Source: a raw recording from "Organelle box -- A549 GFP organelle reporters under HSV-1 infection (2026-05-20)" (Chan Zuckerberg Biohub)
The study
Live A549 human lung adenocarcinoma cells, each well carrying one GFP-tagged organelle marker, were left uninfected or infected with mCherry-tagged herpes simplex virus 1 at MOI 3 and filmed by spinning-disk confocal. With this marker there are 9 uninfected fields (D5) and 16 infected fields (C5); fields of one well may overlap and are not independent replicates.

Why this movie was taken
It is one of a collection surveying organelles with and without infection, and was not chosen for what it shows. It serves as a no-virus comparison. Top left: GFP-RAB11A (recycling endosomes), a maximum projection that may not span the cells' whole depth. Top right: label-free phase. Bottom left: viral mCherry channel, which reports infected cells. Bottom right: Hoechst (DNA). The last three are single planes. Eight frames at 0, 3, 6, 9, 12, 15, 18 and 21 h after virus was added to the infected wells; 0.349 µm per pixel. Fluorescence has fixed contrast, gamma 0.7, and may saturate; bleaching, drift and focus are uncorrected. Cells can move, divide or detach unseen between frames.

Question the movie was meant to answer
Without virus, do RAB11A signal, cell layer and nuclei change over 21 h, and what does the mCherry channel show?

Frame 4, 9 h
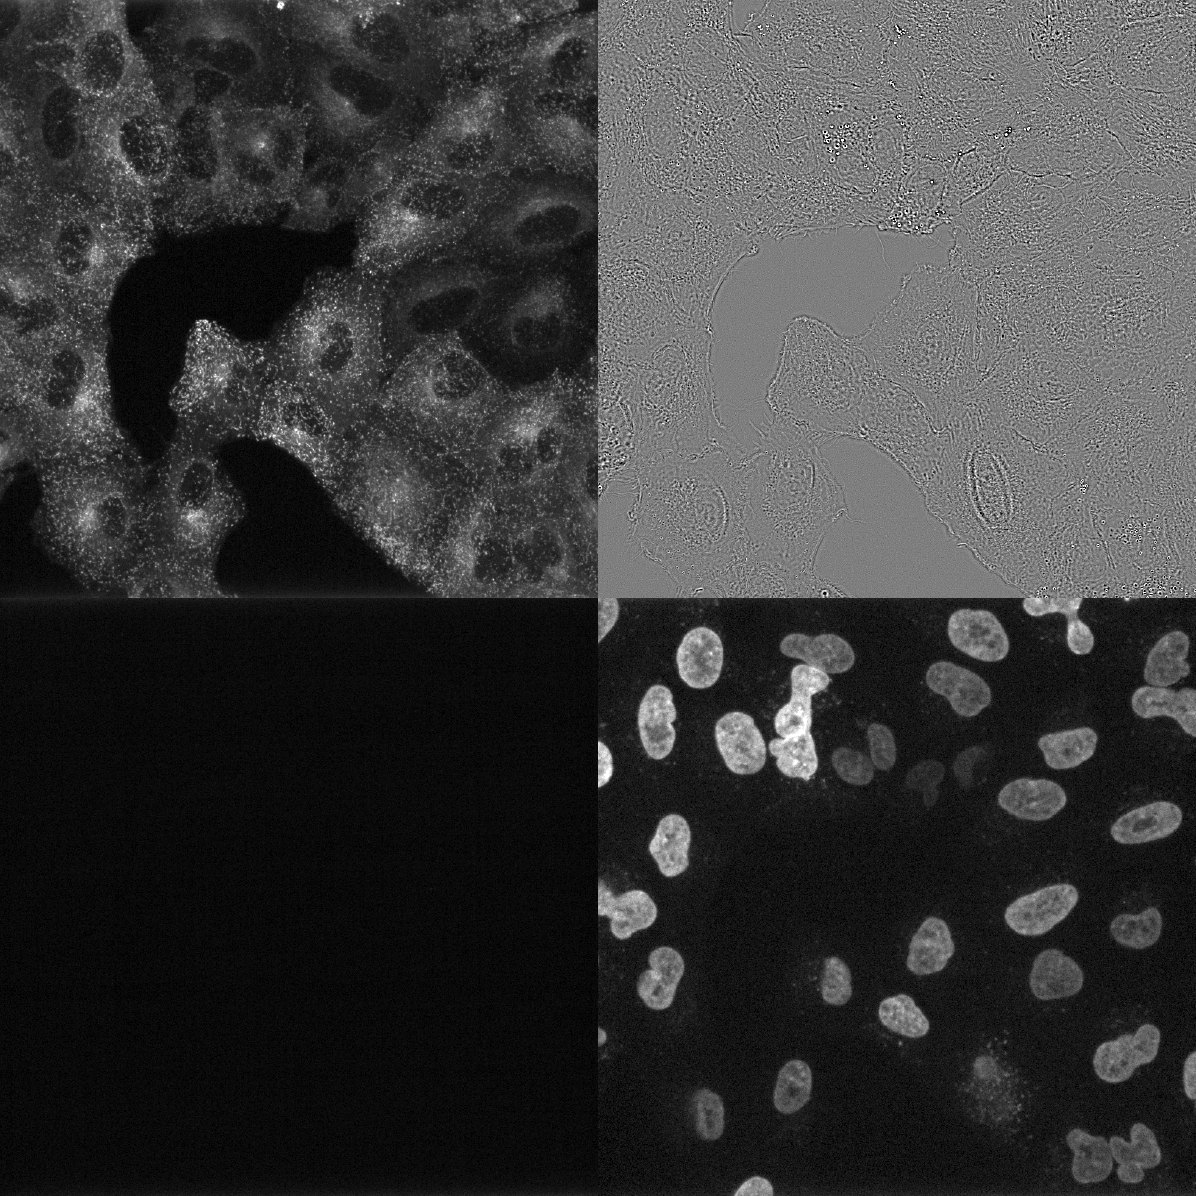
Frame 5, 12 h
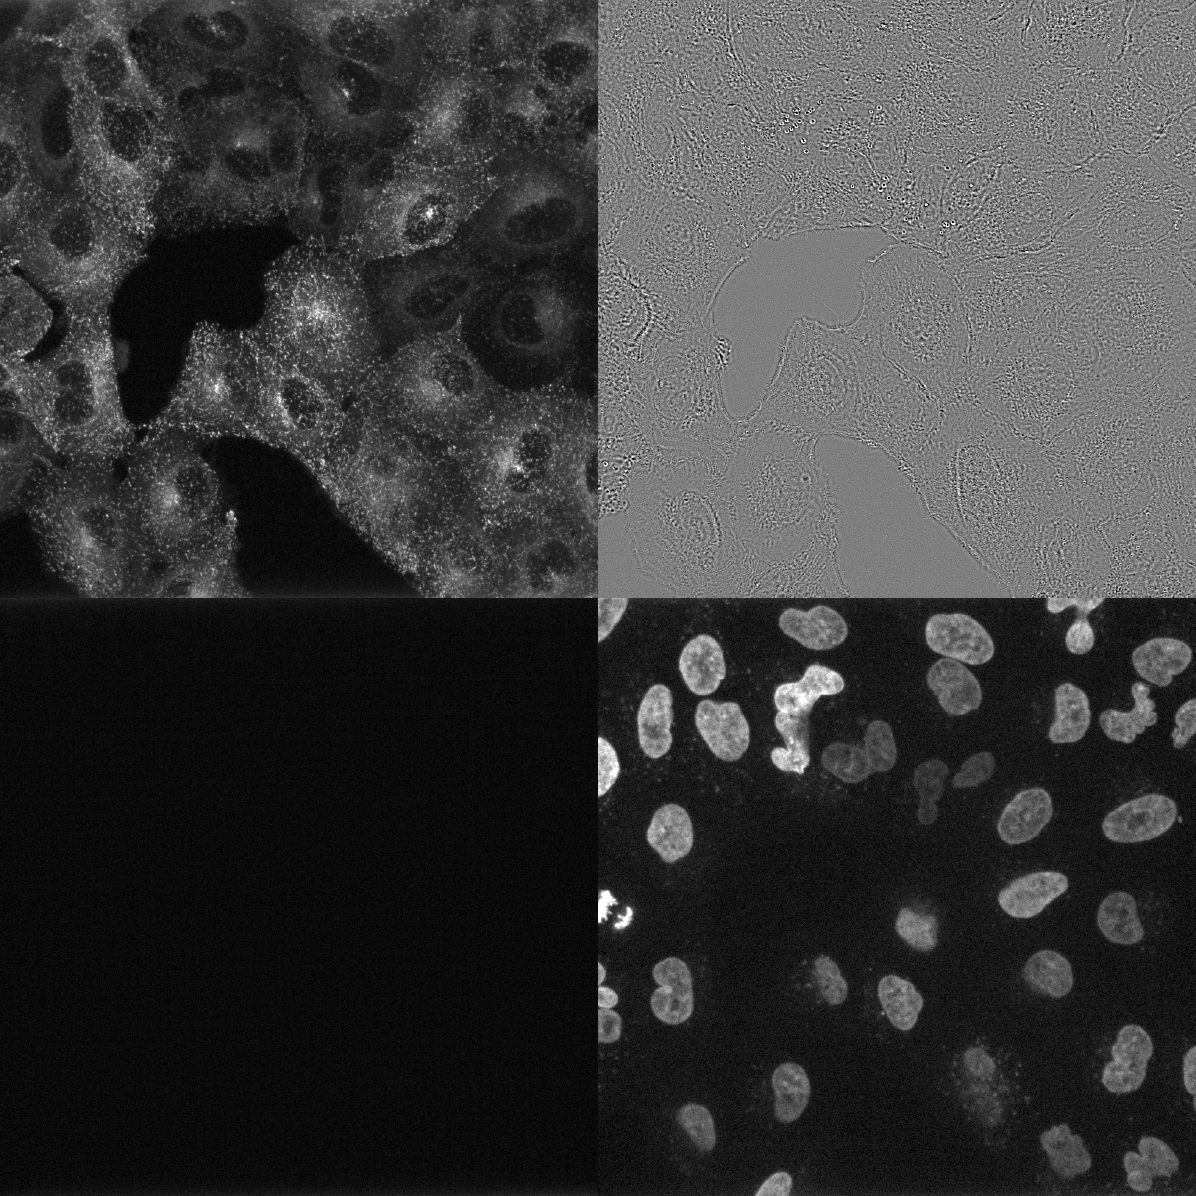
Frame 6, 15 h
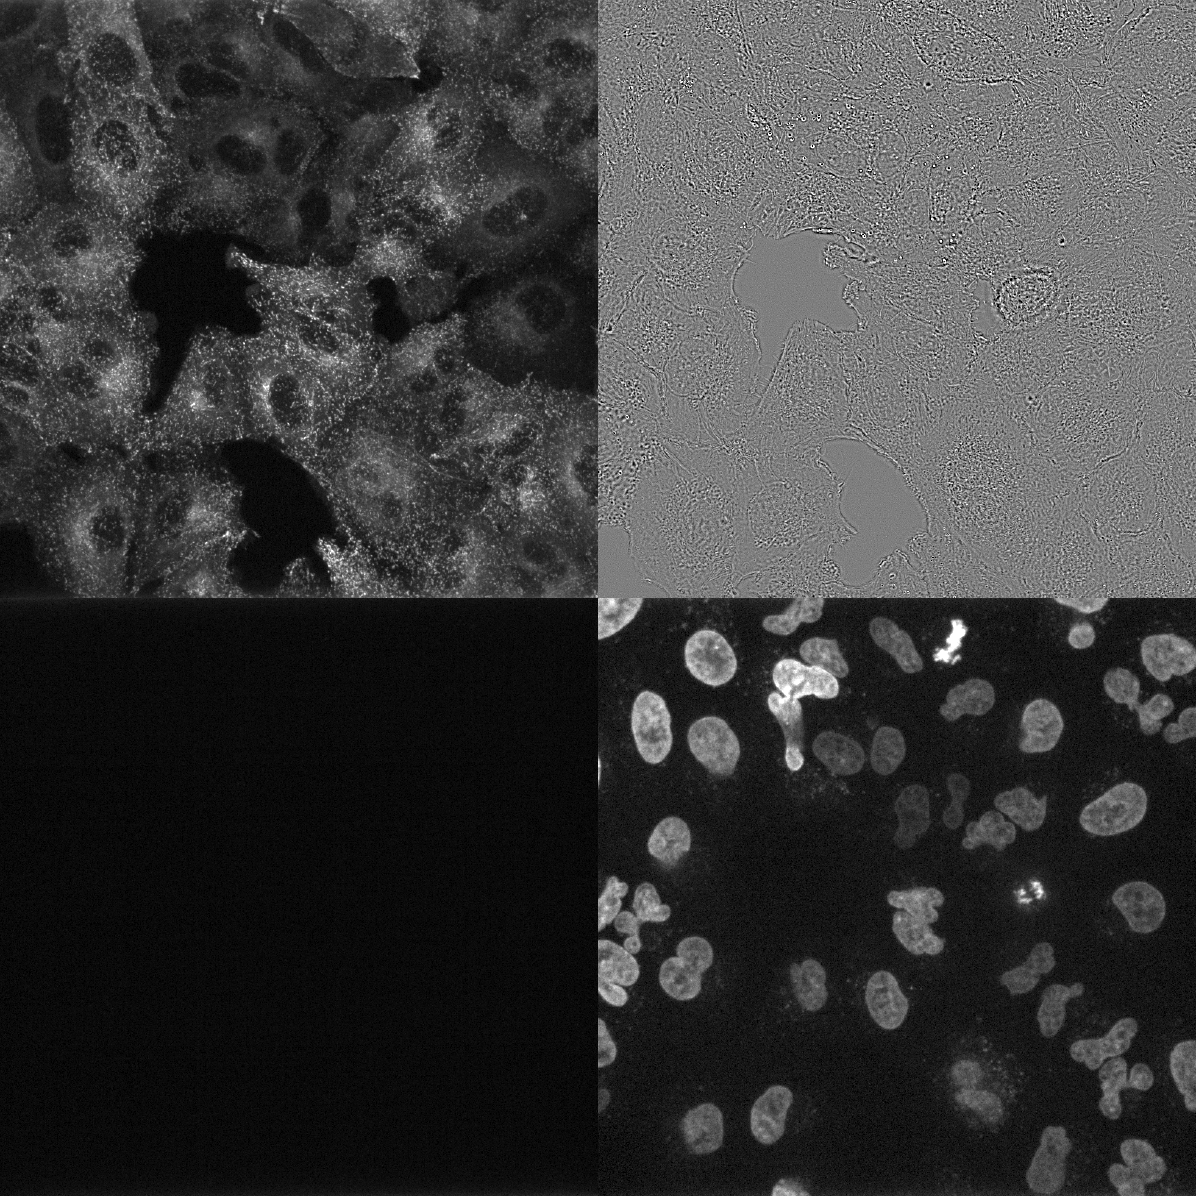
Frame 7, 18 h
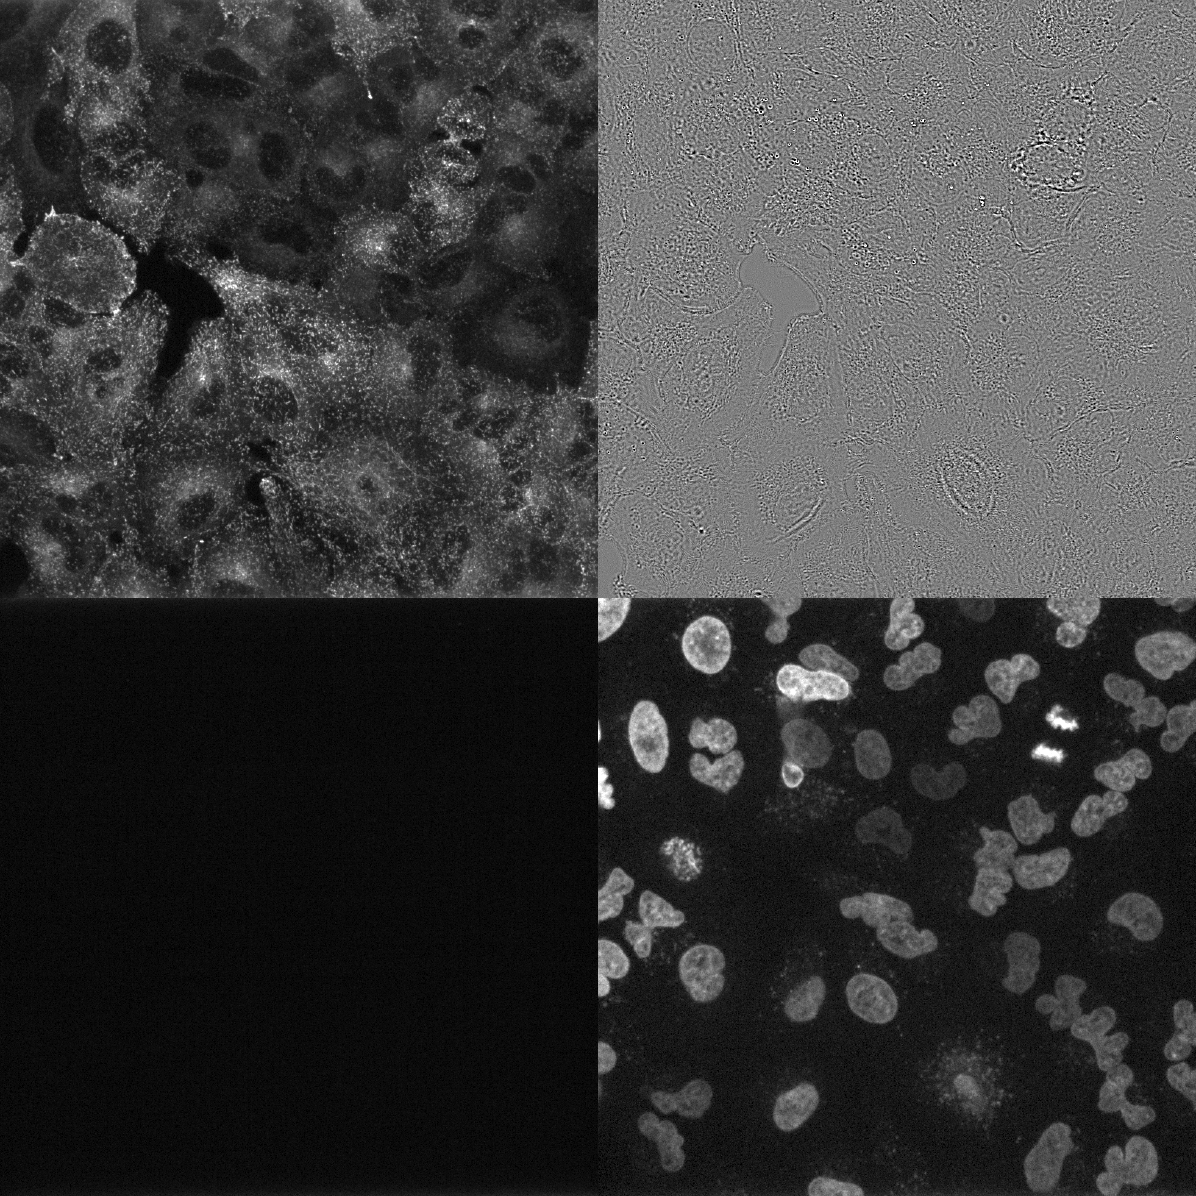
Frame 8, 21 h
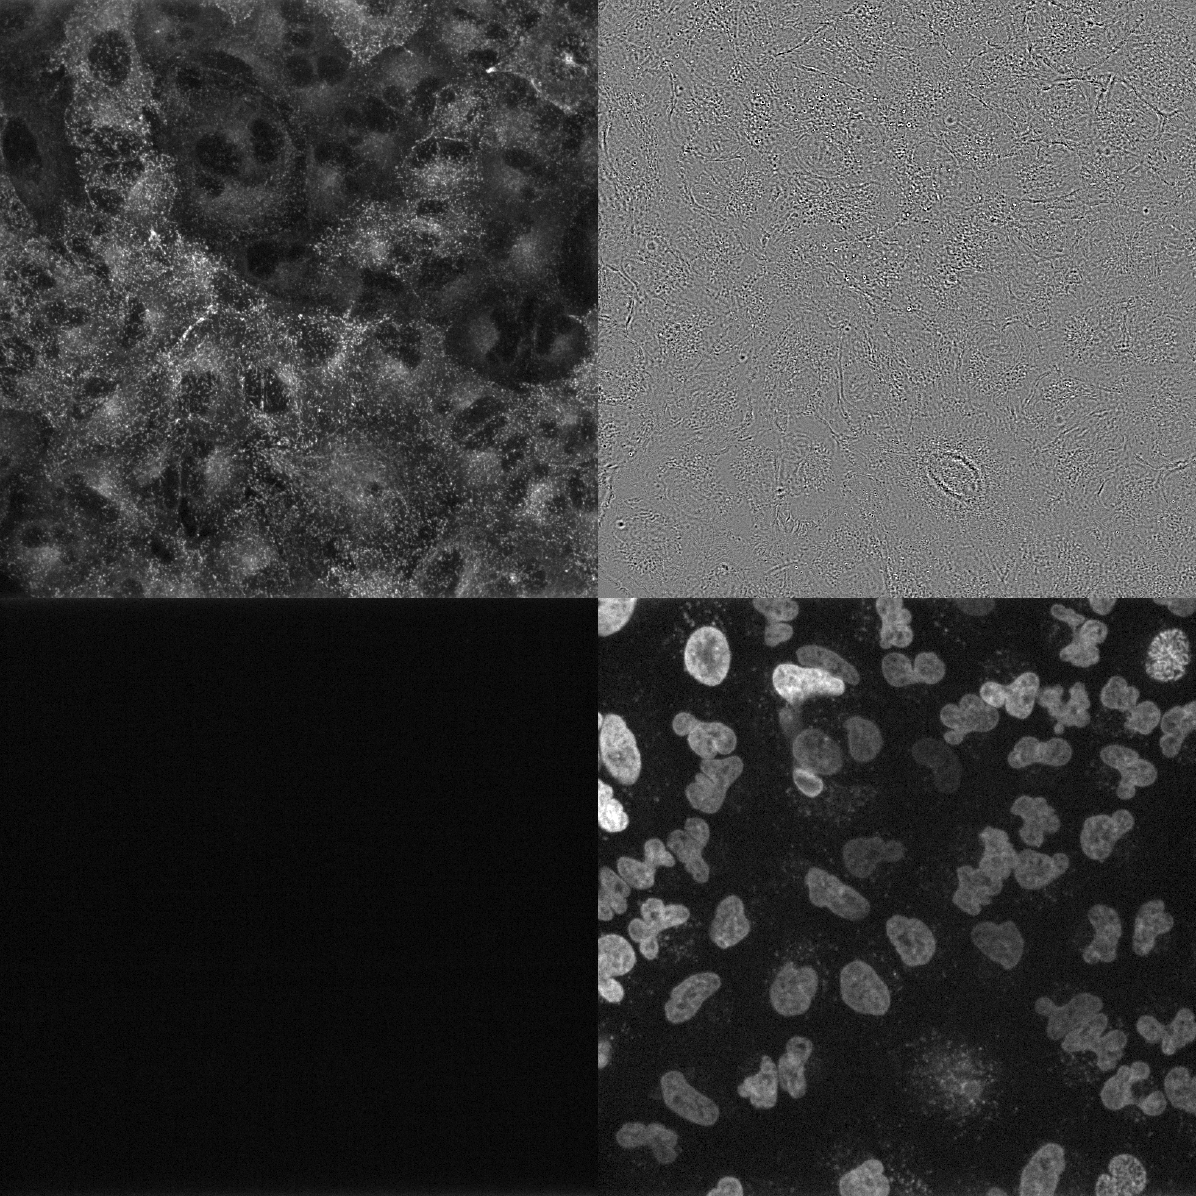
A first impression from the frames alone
Severe nuclear lobing appears to follow mitotic history, not just elapsed time. Seen: up to 9 h most nuclei are smooth ovals and the 6 h mitosis gives two fairly regular daughters. From 15 h, close pairs and clusters of strongly lobed nuclei appear where single nuclei stood or mitotic figures were seen, and they fill much of the field at 21 h. Several apparently undivided nuclei, including bright ovals near the bright lobed mass, stay smooth throughout. Inference: lobing is acquired at mitotic exit, and the defect depends on dye and light accumulated before division or on a change in the cells. Crowding alone should also deform undivided neighbours. Known: DNA-binding dyes plus excitation can damage DNA and disturb segregation. This matters for the collection, because lobed nuclei in infected wells could be mistaken for a viral effect. Other uninfected fields reportedly vary, so generality is open.

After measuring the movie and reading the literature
Lobed nuclei appear around division, without virus
In one uninfected field of lung cancer cells, daughter nuclei were less smooth than the parent nucleus in all 9 late divisions followed by hand (clearly so in 8), while the 3 nuclei followed undivided to the end stayed fairly smooth; the cause was not tested.

The tests that would settle the cause, dye-free cells and cells kept dark, are not in this collection, and the 3 h gaps prevent continuous tracking. What can be shown is an association with division in one uninfected field.

Lobed nuclei multiply there after 12 h. I followed nine nuclei by hand through divisions between 12 and 21 h. Parents were smooth (solidity 0.946-0.977) and their 18 daughters had a median of 0.898. Daughter mean fell in nine of nine, clearly in eight. Three of three nuclei followed undivided to 21 h stayed fairly smooth in the same crowded sheet (0.947-0.977), as did all six measured before their own division at 18 h. Time or crowding alone therefore fits poorly. But tracking was unblinded, a lobed pair is partly recognised by being lobed, the summed Hoechst of daughters does not match the parent closely, and the mitotic figure itself was seen in only one of these lobed lineages. One nucleus was lobed throughout with no division seen.

The first reader's proposed cause, dye and light accumulated before division, is not established. The 6 h mitosis here and a 6 h anaphase in D5_7 gave smooth daughters, which fits. However, D5_6, in the same well, gave lobed daughters from divisions at 3-9 h. Lobed nuclei were present at 0 h in control and infected fields, before light from this series could build up. Hoechst in undivided nuclei stayed flat, and brighter parents did not give more lobed daughters in eight lineages. Staining before time zero may still contribute.

I favour a tendency of these cells that predates filming, exposed by a wave of divisions; that is inference. Lobing faded in one pair and one further daughter, but persisted in others. Hoechst is a single plane, so tilted or stacked nuclei can look notched and lobes out of plane are missed; that should not select divided nuclei only. Most parent and undivided values hold across thresholds.

The record reports no nuclear shape result. The nearest paper opened, PMC13327547, shows progerin-expressing nuclei lobulating only after mitosis. Peroxide also deforms nuclei mainly in mitotic cells (PMC6548778), and light-activated dye damage at anaphase is published (PMC10509460). What remains new is small: a similar association in untreated A549 in one field. The practical point is firmer: lobed nuclei occur without virus and, in both infected fields opened, at 0 h, so they should not be scored as a viral effect without a matched control.

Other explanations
Probabilities overlap; causes can combine.
1. Hoechst plus accumulated light (the first reader's inference), main or contributing cause, 0.3. For: early daughters smoother than late ones in the main field and partly in D5_7; light-dependent damage is published for a related dye. Against: lobed nuclei at 0 h; D5_6 lobing from 3-9 h divisions (merged pair 0.856; 0.896/0.945 after a 6 h anaphase); Hoechst flat in undivided nuclei (A 1003 to 994, B 1054 to 1120); brighter parents did not give worse daughters (rho +0.76, n = 8, p = 0.03, opposite in sign to prediction, weak). The deciding test, dye-free or dark controls, is missing.
2. Crowding alone, 0.05: against, undivided nuclei in the same sheet stay smooth. Crowding acting on soft new nuclei, 0.15, untested.
3. Transient early-G1 irregularity, 0.35 as part of the answer. For: H and one P daughter recover. Against: J, C and the other P daughter remain lobed 3 h later.
4. Imaging or analysis artefact, 0.07. The Hoechst panel is a single plane, not a projection or average, so a tilted or stacked nucleus could look notched or split, and lobes outside the plane are missed. Size reduction, gamma 0.7 and 3 h sampling cannot readily make only divided nuclei lobed; parent/undivided values are stable over thresholds apart from one loose-threshold value (A 0.933); touching daughters in that sweep are merged and therefore exaggerated. Wrong lineage links remain possible.
5. Virus: not expected in this well; the mCherry panel looks empty by eye in the supplied sheet and was not measured.

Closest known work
NEAREST, opened in passages: PMC13327547. Progerin-expressing U2OS nuclei, imaged live with NucBlue, keep a regular shape until division and become lobulated only after mitosis and envelope reassembly. Same: division-dependent lobing. Different: needs progerin, and its controls had under 3% misshapen nuclei. Left as new here: only that a similar association is seen in 9 lineages of one uninfected A549 field with no progerin.
PMC6548778 (passages opened): H2O2 alters nuclear shape more in mitotic than asynchronous HeLa cells via PP2A and envelope reassembly; a possible route for oxidative stress, untested here.
PMC13761373 (abstract passage): blebs typically form within 12 h of mitotic exit; blebs, not lobes.
PMC10509460 (passages opened): SiR-DNA plus imaging light gives dose-, time- and light-dependent anaphase bridges; different dye and outcome.
PMC11468280 (passages opened): Hoechst lowers proliferation from 57 nM; tested light without dye did not. No lobing result in passages read.
PMC10308086 (search abstract only): says nuclei are rounded immediately after mitosis and deform later, a partial contrast.
PMC5870926 (search abstract only): KPNA7 loss gives mitotic defects and deformed nuclei.
My searches returned no report of untreated A549 acquiring lobes at division; they were few and open-access only.

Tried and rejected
- Per-field automatic solidity as the main test: touching nuclei merge. Replicate trends were weak: D5_7 0.15 to 0.24; D5_6 0.08 to 0.27 but already 0.25-0.27 from 3 to 9 h; D5_0 0.12 at 0 h but 0.26-0.36 from 3 h.
- Infected fields as a no-division control: rejected, because infection changes Hoechst to rims and fragments and virus confounds.
- Seed splitting failed for H and M; H was redone with a straight cut, M excluded.
- Wrong labels dropped: 'C daughter 22' and 'C parent 18'; the 12 h value 0.786 came from the bright mass.
- Dye-dose test: wrong sign, n = 8, weak.
- 'Early divisions are always smooth': rejected by D5_6, by one D5_7 nucleus (0.877) and by a dim main-field pair.
- 'Lobing is permanent': rejected by H. 'Lobing always fades': rejected by J, C, P.

